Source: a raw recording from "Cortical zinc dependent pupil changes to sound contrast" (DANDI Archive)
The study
Awake head-fixed mice heard background random chords of equal mean level but low or high contrast (narrow or wide spread of sound levels) while auditory cortex was imaged and the pupil filmed. The authors test whether contrast changes pupil diameter and whether this depends on synaptic zinc, using the zinc chelator ZX1, ACSF vehicle, and mice lacking the vesicular zinc transporter ZnT3.

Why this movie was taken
It is one trial of many, not chosen for its content. Male ZnT3 knockout, 53 days old, before any chelator. Right auditory cortex, two-photon, 5 frames/s, 170 frames, 0 to 33.8 s. GCaMP6f (CaMKII promoter, mainly excitatory neurons) brightens as calcium rises with firing. Left: fluorescence. Right: dF/F against each pixel's 25th percentile in the clip, -7.3% (black) to +56.0% (white); field-wide mottling there can be the brain shifting in depth. No sound 0 to 4 s; high contrast (40-70 dB) 4 to 14 s; low contrast (50-60 dB) 14 to 24 s; then no sound. Authors' motion-corrected copy, smoothed over three frames, cropped; no bleaching correction by us. Scale not recorded; no pupil values given; the picture may be rotated or mirrored.

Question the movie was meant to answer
In a mouse without synaptic vesicle zinc, does fluorescence in auditory cortex change with sound onset, contrast switch or sound end, and if so, where and when?

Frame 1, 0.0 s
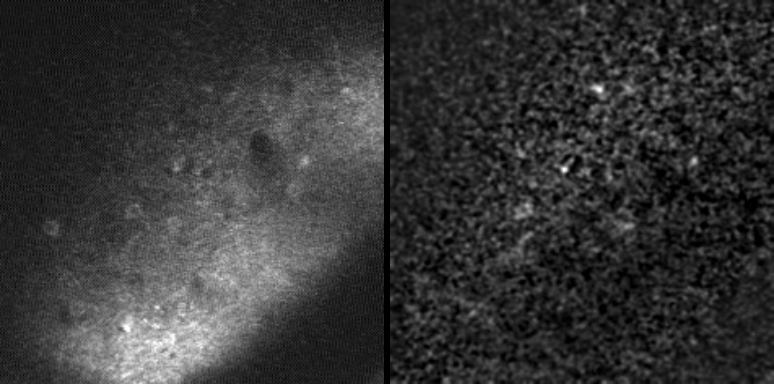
In the silence before any sound, this patch of auditory cortex is mostly quiet, with a few small, scattered calcium elevations that are probably spontaneous firing. Excitatory neurons carry GCaMP6f, and several appear as faint rings because the indicator fills the cytoplasm and is largely kept out of the nucleus. The diffuse glow around them is neuropil, the mesh of dendrites and axons whose summed calcium can report population activity even where cell bodies are hard to separate. The dark oval among the cells is probably a blood vessel, which contains no indicator; the dark area beyond the glowing band may be a larger vessel's shadow or the edge of expression.

Normally, thalamic and cortical inputs release glutamate when sound arrives, pyramidal cells fire, and inhibition and adaptation adjust their gain to the spread of sound levels. In other work, ZnT3 loads zinc into some glutamatergic vesicles, and the released zinc modulates glutamate receptors and cortical gain. This knockout lacks that source, so the trial asks how the circuit handles sound onset, contrast and offset without it.

Now dF/F is near baseline across the neuropil, with brighter spots only at a few sites, some soma-sized; pixel noise or slight movement could explain the smallest.

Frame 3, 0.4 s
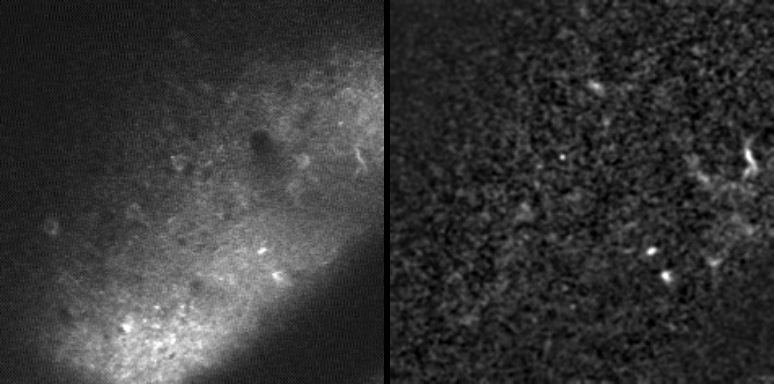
Still in silence, a few fine neuronal processes brighten within about 0.4 s. A thin, slightly bent segment beyond the vessel, probably dendrite, and two compact spots near the dark margin go from barely visible to among the highest dF/F in the field, and a little of the neuropil between the vessel and the margin rises faintly with them. Calcium entering dendrites during spontaneous spikes or local synaptic input could do this, with the spots being branches crossing the imaging plane.

A small shift in depth may contribute. The cell beside the presumed vessel changes from a compact spot to a broader, fainter ring, and another soma's outline sharpens. However, the vessel keeps its size and the fine pattern of the tissue stays closely matched, so calcium entry is the better explanation for such bright, selective sites.

With no sound playing, this is not an auditory response; it shows how large silent-period fluctuations can be, against which any later change must be judged.

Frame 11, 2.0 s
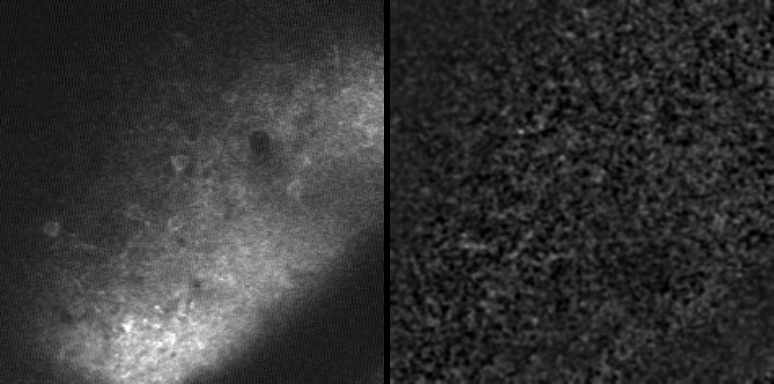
Still in silence, one excitatory neuron in the middle of the field probably fires a brief spontaneous burst. Its faint soma, already somewhat raised at the very start, brightens between 0.6 and 1.0 s to nearly 50% above baseline, then fades through 1.4 s to about 10% by 1.8 s. Calcium entering with spikes and then being pumped out and buffered fits this decay, and neighbouring cell outlines hold fairly steady, so movement is a weaker explanation here. A tiny spot beside it rises too but is still bright at 1.6 s, so it may be a separate bouton, spine or dendrite rather than this cell's own branch.

The earlier bright process and two spots fade in place: the spots are nearly gone by 1.0 s and the process by 1.4 s, with its signal roughly halving every 0.2 s. Calcium clearance after one brief entry can account for that pace without a change of depth.

By 2.0 s, neuropil and somata are close to baseline. Nothing spread through the population, leaving a quiet circuit two seconds before sound.

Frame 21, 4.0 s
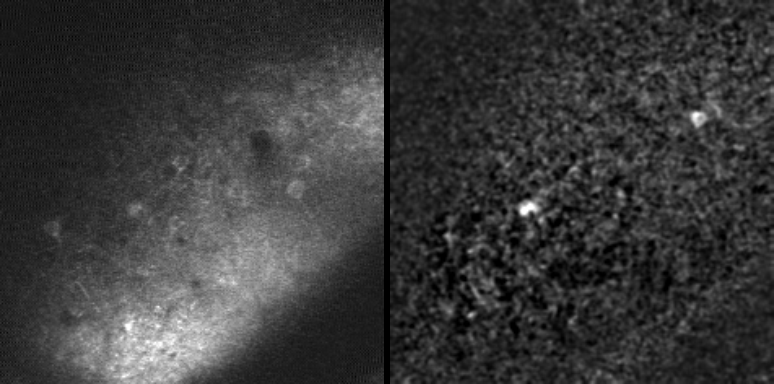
The same mid-field excitatory neuron probably fires again, now in a much stronger spontaneous burst, still in silence. Its soma starts to brighten at 2.4 s, is a vivid ring around its nucleus by 2.6 s, and in fluorescence peaks near 3.0 s at more than twice its baseline. It stays high through about 3.4 s, then falls to about a third of the peak by 4.0 s. Repeated spikes would keep calcium entering faster than pumps clear it. Other somata and the presumed vessel hold steady through the rise, and neuropil gains only about 1%, so the event is local to this cell, which is the most active neuron so far.

At 4.0 s a second soma beyond the vessel brightens, just as sound begins. However, by 3.8 s several somata change outline and the neuropil turns more mottled, so the tissue is moving, perhaps because the animal moves, and this may account for part of the new spot and of the first cell's dimming. Only later frames can show whether sound drives a response.

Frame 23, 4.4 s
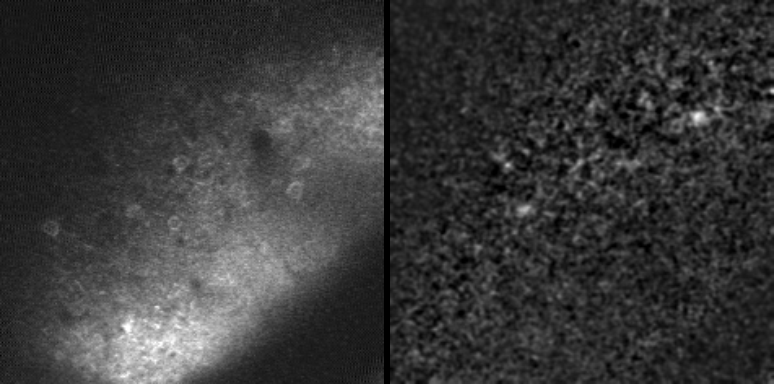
As high-contrast sound begins, one neuron beyond the vessel probably fires, and the neuropil gains a small, uneven rise. The soma is flat through 3.6 s, climbs between 3.8 and 4.2 s to about 50% above baseline, with a thin curved process beside it that may be its dendrite, and is already falling at 4.4 s. Smoothing spreads each frame only to its neighbours, so its start matches sound onset to within about 0.2 s. One such coincidence cannot separate a sound-driven spike burst from a spontaneous one.

Neuropil rises by about 2.5% on average at 4.0 to 4.2 s, up to 6% around and beyond the vessel but hardly at all in the brightest band. Weak onset input could do this. However, the tissue visibly shifts from 3.8 s, several rings sharpen, and one newly appears in mid-field with little dF/F change at its site, so movement is at least as likely a cause of this patchy change.

The neuron that burst in silence keeps fading, as expected if pumps are clearing its calcium without new spikes.

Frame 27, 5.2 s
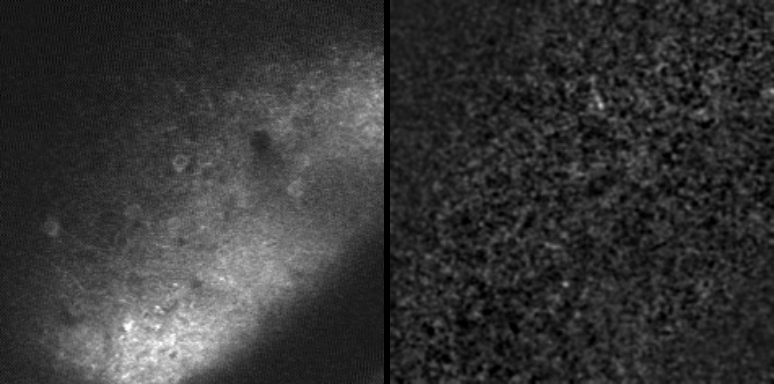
By 1.2 s into the high-contrast sound, the small neuropil rise at onset has gone and the excitatory population is back near baseline. Both soma transients have ended: the neuron beyond the vessel loses most of its signal between 4.4 and 4.8 s, and the mid-field neuron fades more gradually, to near baseline by 5.2 s. Calcium clearance without renewed spiking explains this, so neither cell shows sustained firing to the continuing chords. A large, lasting population response is therefore unlikely here, though sparse or weak activity could be missed. That does not point to the missing zinc, because this trial has no control beside it.

A short, thin process, probably a dendrite, emerges by about 4.8 s and stays modestly bright through 5.2 s, at a site that was also bright in the first silent frame. Local calcium entry could cause it, but movement is a strong alternative: the tissue is still slightly displaced around 5.0 s, the mid-field ring fades, and an outlying soma changes from an open ring to a filled spot, as if now cut above or below its nucleus.

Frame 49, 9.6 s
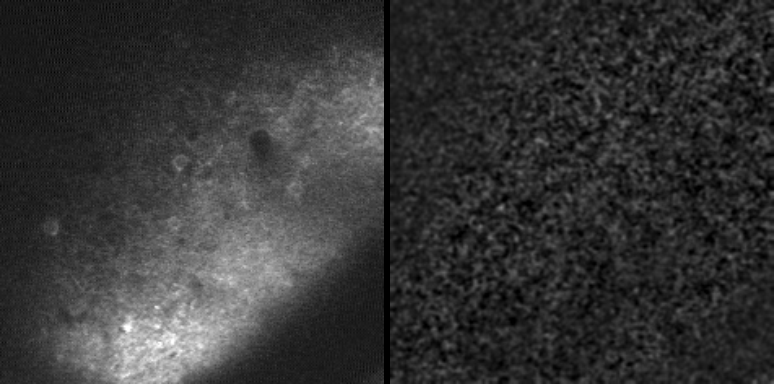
Through the middle of the high-contrast sound, the excitatory population stays quiet: no soma has a clear transient in these frames, and neuropil dF/F remains near baseline at 9.6 s, 5.6 s after onset. Continuing chords therefore drive no sustained, shared calcium rise here. Sparse spiking, strong adaptation or a patch poorly tuned to these sounds could each explain that, and single spikes could be lost in the noise.

The main activity is in the thin, probably dendritic process, which is lost by 6.0 s, bright again at 6.6 s, still visible at 7.4 s and nearly gone by 8.2 s. Repeated local calcium entry, from synaptic input or back-propagating spikes, fits these times. So does the process moving in and out of the imaging plane: the mid-field ring comes and goes, and the outlying soma returns from a filled spot to an open ring. Other tiny spots, near the dark margin at 6.6 s and in mid-field at 7.4 s, are equally brief and do not spread to neighbours.

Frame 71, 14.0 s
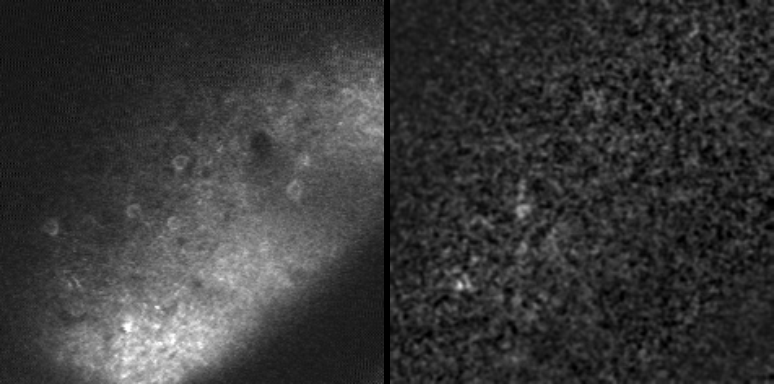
The excitatory population stays quiet through the rest of the high-contrast sound, with neuropil dF/F near baseline apart from a slight rise near 11 s, and no soma transient from 9.6 to 13.4 s. Ten seconds of chords therefore produce no visible build-up of shared calcium in this patch, though sparse firing could be missed.

At 14.0 s, as contrast drops, the mid-field neuron that burst in silence becomes active again: it shows a clear ring about 25% above baseline, and short paired processes, probably dendrites, brighten farther toward the edge of the labelled band. Calcium entry with a few spikes best explains both. Some outlines sharpen, so a little movement in depth is possible, but the tissue as a whole stays closely matched to earlier frames.

Both sites are near baseline at 13.6 s and begin to rise by 13.8 s, which smoothing alone could produce from activity starting at 14.0 s. They therefore start with the contrast switch to within about 0.2 s. This neuron also fired without sound, so a single coincidence does not yet make it a response to the switch.

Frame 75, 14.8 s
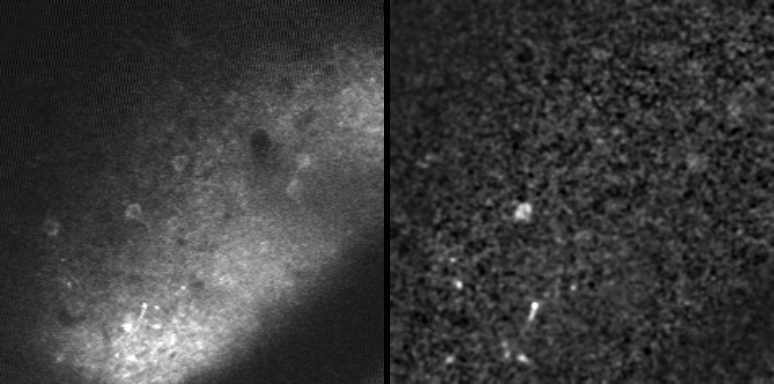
In the first 0.8 s after the drop to low contrast, a shared calcium rise begins: neuropil dF/F climbs from about 1% at 14.0 s to 3.5% at 14.8 s, with the brightest changes in one soma and several fine processes. The mid-field neuron peaks at 14.2 s with a thin process beside it, roughly halves by 14.6 s, then brightens again by 14.8 s. New spikes could cause that second rise. The soma returns as a rounder ring with a different process beside it, so a slight change in depth may add to it, although the wider tissue pattern holds steady.

A short process with a bulbous tip, probably dendrite, emerges at 14.2 s near the dark margin and stays bright from 14.4 to 14.8 s, joined by small spots nearby. Rising together, they could be branches of one neuron, or of several sharing input. They lie far from the process and spots that flashed at 0.4 s in silence, so a different set of dendrites is now active. Whether the switch, a change in the animal's state or chance set this off cannot be told from one trial.

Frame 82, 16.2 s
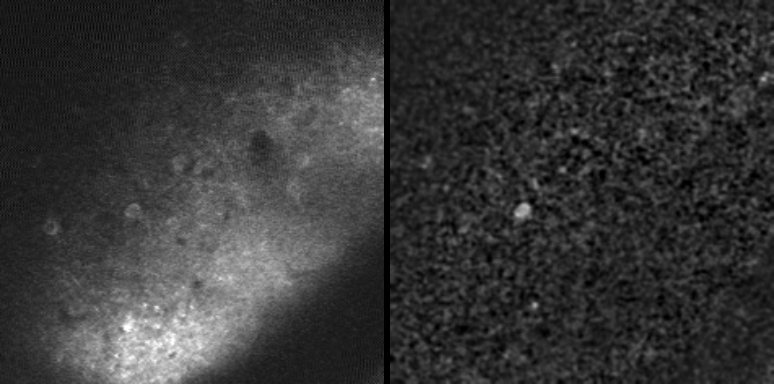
About 1 s into the low-contrast sound, calcium rises across the labelled tissue as the mid-field neuron fires a strong burst. Neuropil dF/F reaches about 4.5% above its earlier level near 15.0 to 15.2 s, with almost every part of the labelled field rising, and returns to within 1% of baseline by 16.2 s. Summed activity in many dendrites and axons would give this even, brief rise; the tissue pattern and vessel change little, so displacement explains it poorly.

The soma jumps from modest dF/F at 14.8 s to display saturation by 15.0 s, peaks near 15.6 s at about twice its baseline fluorescence, then falls to a modest ring by 16.2 s. Repeated spikes would sustain the plateau and calcium clearance the decline. A ring-shaped soma beside the vessel gains a modest 15%.

The process with a bulbous tip dims as this soma surges, peaks near 15.4 s with spots near the dark margin, and fades with them. It probably does not belong to that neuron; shared input or a change in arousal could link these sites.

The rise follows the contrast drop, but this neuron burst as strongly in silence, so one late event is not clear evidence of a contrast response.

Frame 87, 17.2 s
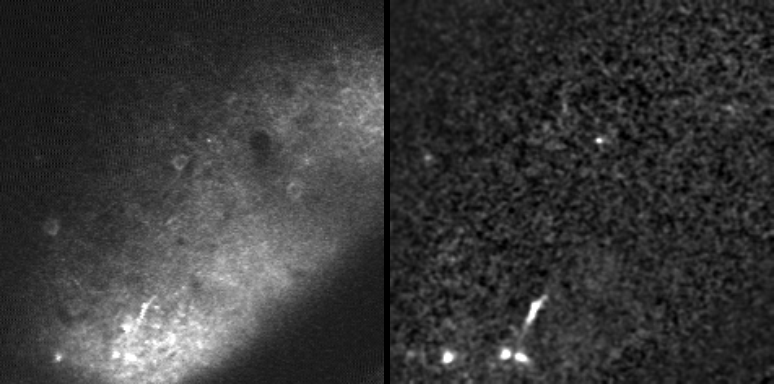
The bursting mid-field neuron returns to baseline by about 16.6 s while nearby outlines hold fairly steady, so calcium clearance without new spikes probably accounts for this last part of its decay.

The same bulbous process, probably a dendrite, and the same three compact spots near the dark margin then brighten together a second time, now without that neuron. They emerge at 16.8 s and reach display saturation by 17.0 to 17.2 s, about 3 s into low contrast. Their repeated grouping at fixed sites suggests branches of one dendritic tree, filled with calcium at once by back-propagating spikes, or processes sharing the same input. One ring beside the vessel sharpens, so a little movement in depth is possible. But the vessel keeps its size and the tissue pattern stays matched, which favours real calcium entry.

A tiny spot beside the vessel joins by 17.0 s. Neuropil gains about 2% overall and about 4% in the bright band around these processes, a weaker and more local echo of the rise at 15 s, so a second event specific to contrast remains unsupported.

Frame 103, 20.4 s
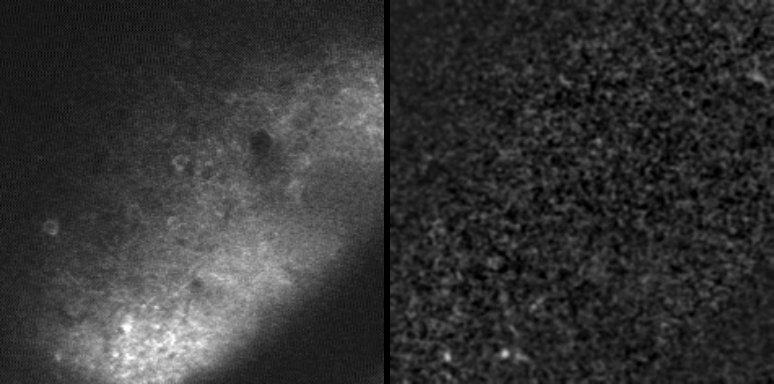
The excitatory population returns to quiet through the middle of the low-contrast sound. No soma has a clear transient, and neuropil dF/F shows only a brief, slight rise near 19 s, about 2% overall and 4% in the bright band, before it is back near baseline at 20.4 s, 6.4 s after the contrast drop. As in high contrast, continuing chords build no lasting shared calcium signal here.

The process and spots near the dark margin lose nearly all their signal by 17.8 s, with a short remnant of the process lasting slightly longer. The brightest spot loses about half its signal every 0.2 s, a decay fast enough for GCaMP6f after brief firing, and the sites fade in place, so clearance alone can explain it.

At 20.4 s two of those spots return modestly, with a weaker third and a faint trace of the process. Their repeated grouping fits branches of one neuron. However, the tiny distant spot beside the vessel also faintly returns, which fits shared input better than one local dendritic tree. No sound transition accompanies this return.

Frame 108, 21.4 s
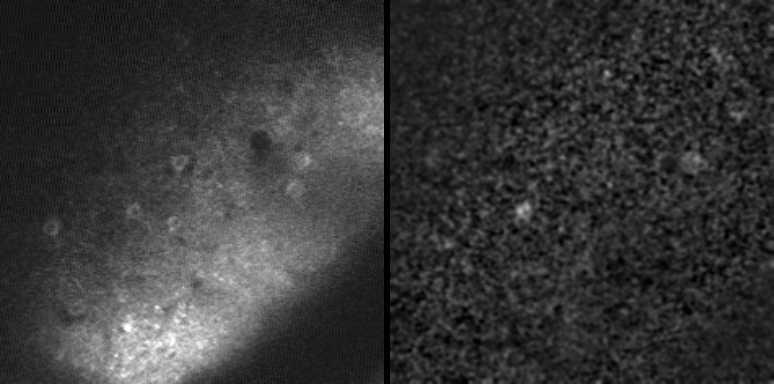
The same process and spots near the dark margin, probably dendrites, go through a third brief, joint calcium rise. They reach high dF/F, with some sites near display saturation, by 20.6 s, hold through 20.8 s, fade unevenly at 21.0 s and are almost gone by 21.2 s. The tiny spot beside the vessel follows nearly the same course. The main soma rings change little during the rise, so real calcium entry, from shared input or back-propagating spikes, gains support. However, the process goes from straight to bent to a single spot, as expected if the plane slides slightly along a tilted branch, so depth movement may still shape its outline.

As this group disappears, the mid-field neuron that burst earlier emerges as a ring by 21.2 s and gains about 28% dF/F by 21.4 s, while the ring-shaped soma beside the vessel, not the cell active at sound onset, gains a fainter 17%. Weak firing in both is the simpler reading, since the wider tissue pattern stays matched, though a small depth shift is possible. Neuropil stays within about 1% of baseline, and the sound does not switch, so neither change marks a contrast response.

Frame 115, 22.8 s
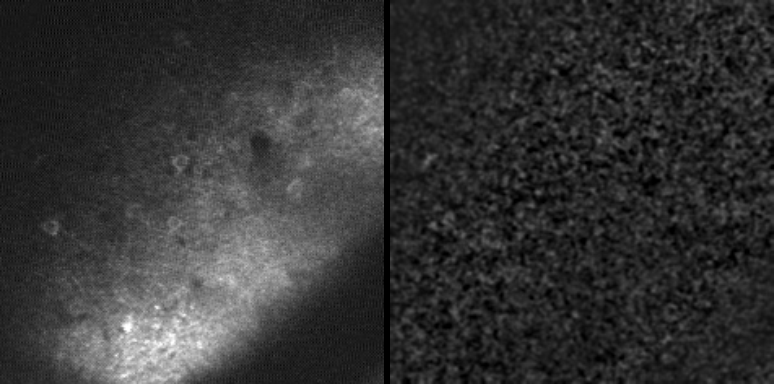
The excitatory population remains quiet near the end of the low-contrast sound, with activity reduced to a few tiny sites and neuropil dF/F drifting about 1% below its baseline by 22.8 s. The rises in the mid-field soma and the soma beside the vessel fall to about 10% by 21.8 s and are gone soon after. Calcium clearance after weak firing fits this, and both dim cells lose definition in fluorescence as their calcium falls; nearby structure stays matched, so movement is not needed, though a small shift cannot be excluded.

A pinpoint beside a ring-shaped soma emerges by 21.6 s and lasts through 22.4 s; a second, nearer the vessel and active in each of the earlier dendritic events, is brightest at 22.4 s, this time without the process and spots near the margin. Both are nearly gone by 22.8 s. Local calcium entry in dendritic spines or axonal boutons is possible, since the neighbouring soma does not brighten, but thin processes crossing the plane would look alike. So would a faint short streak, probably a process, that appears in the dimmer tissue by 22.4 s and persists. None coincides with a sound change.

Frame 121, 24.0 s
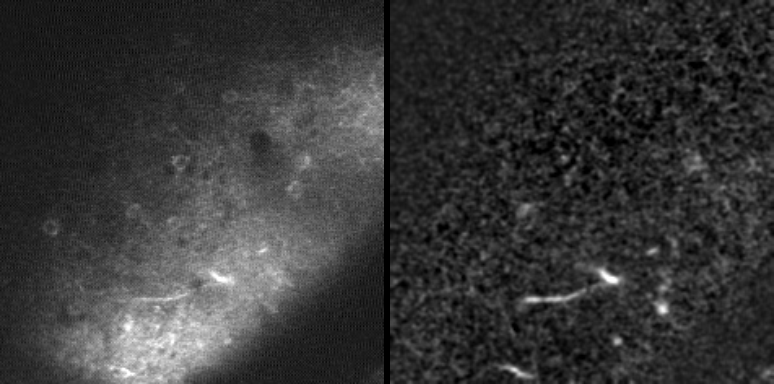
Several fine neuronal processes, probably dendrites, brighten together just as the low-contrast sound ends, after a quiet second in which neither somata nor neuropil gain shared calcium signal. A long, thin process is faintly visible at 23.8 s. By 24.0 s it and a thick segment in line with it are bright, the segment near display saturation, along with another process deeper in the brightest neuropil and spots near the dark margin. Back-propagating spikes or synaptic input could raise calcium this quickly, and the aligned pieces may be one branch.

Depth movement is a strong competitor. At 24.0 s the vessel's outline softens, a mid-field ring fades and a persistently bright neuropil spot dims, while two somata gain only modest dF/F as their outlines sharpen. Similar groups appeared in silence and mid-sound.

Smoothing mixes frames across sound end, so the faint signal at 23.8 s cannot show whether the rise preceded it. Neuropil shows no general rise, so a population offset response is not evident yet.

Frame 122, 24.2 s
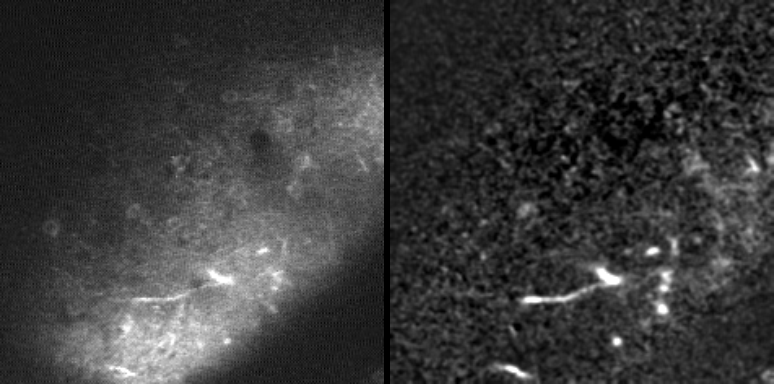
Within about 0.2 s of sound end, calcium signal strengthens in many fine processes at once, and part of the neuropil begins to join. The long process and thick segment now form a nearly continuous bright line, supporting the idea that they are one branch, probably a dendrite. Spots near the dark margin rise to display saturation as a row, and a short process lights beyond the vessel. Two of these spots and this process are the same sites that flashed together at 0.4 to 0.6 s in silence, when the tissue pattern was steady. Real calcium entry into the same dendrites is therefore likely, from back-propagating spikes or shared synaptic input.

Between the vessel and the dark margin, neuropil rises about 8% from just before sound end. This could be an offset response, since auditory cortex in other work often fires when sound stops (PMC13725235). However, neuropil around the vessel darkens, and mid-field and outlying soma rings blur, so a depth shift contributes. Somata gain only about 20%, in the mid-field cell and one beside the vessel. Because part of this pattern has already occurred without sound, whether the rise spreads and outlasts the movement will be the better test.

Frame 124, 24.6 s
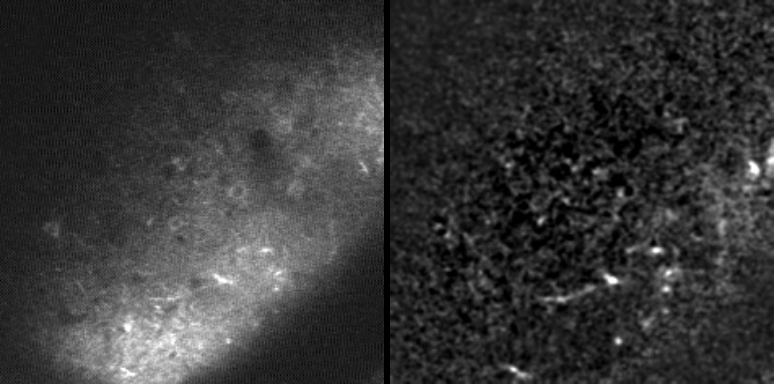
Most of the fine processes are losing calcium signal together about half a second after sound end, as expected if pumps clear a brief calcium entry without renewed spiking. The long process and its thick segment stay bright through 24.4 s, then dim and thin by 24.6 s, as do the spots near the dark margin. GCaMP6f can decay this quickly, and fading at nearly fixed positions fits clearance. Depth movement still contributes, because a ring-shaped soma sharpens beside the vessel with little dF/F gain while the outlying soma's ring fills in.

The short process beyond the vessel does the opposite, reaching display saturation by 24.4 s with a bright neighbour at the edge of view. The neuropil there stays modestly raised, but the rise weakens nearer the dark margin and does not spread, while dF/F falls across mid-field. A local offset response remains possible; a population-wide one is not supported, since somata show no shared surge.

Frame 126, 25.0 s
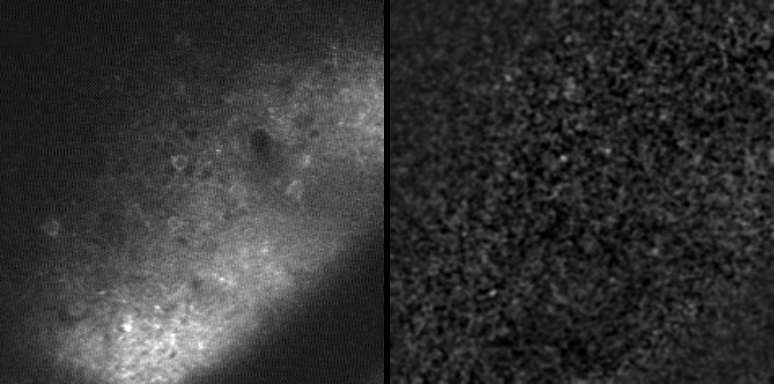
The offset-related activity ends within about a second of silence, as calcium is cleared and the tissue settles back. The process beyond the vessel, near saturation at 24.6 s, thins to a slanted streak at 24.8 s and is almost gone by 25.0 s, halving about every 0.2 s, the same pace at which it faded in steady tissue after its flash in silence. The thick dendritic segment and the spots near the dark margin also shrink to remnants, then approach baseline. Calcium clearance without new spikes can explain this.

Movement also reverses. The dark patches in mid-field neuropil vanish, the ring-shaped soma that had come into view beside the vessel fades, the vessel's outline sharpens and the outlying soma's ring reopens, so the plane has returned to its usual depth. It may hasten the loss of some sites.

The neuropil patch near the margin subsides with the processes, and average neuropil settles about 1.5% below baseline, close to its level just before sound end. The rise neither spread nor outlasted the movement, so it gives little support for a population offset response; brief dendritic calcium entry, perhaps alongside movement by the animal when sound stopped, remains the likelier event.

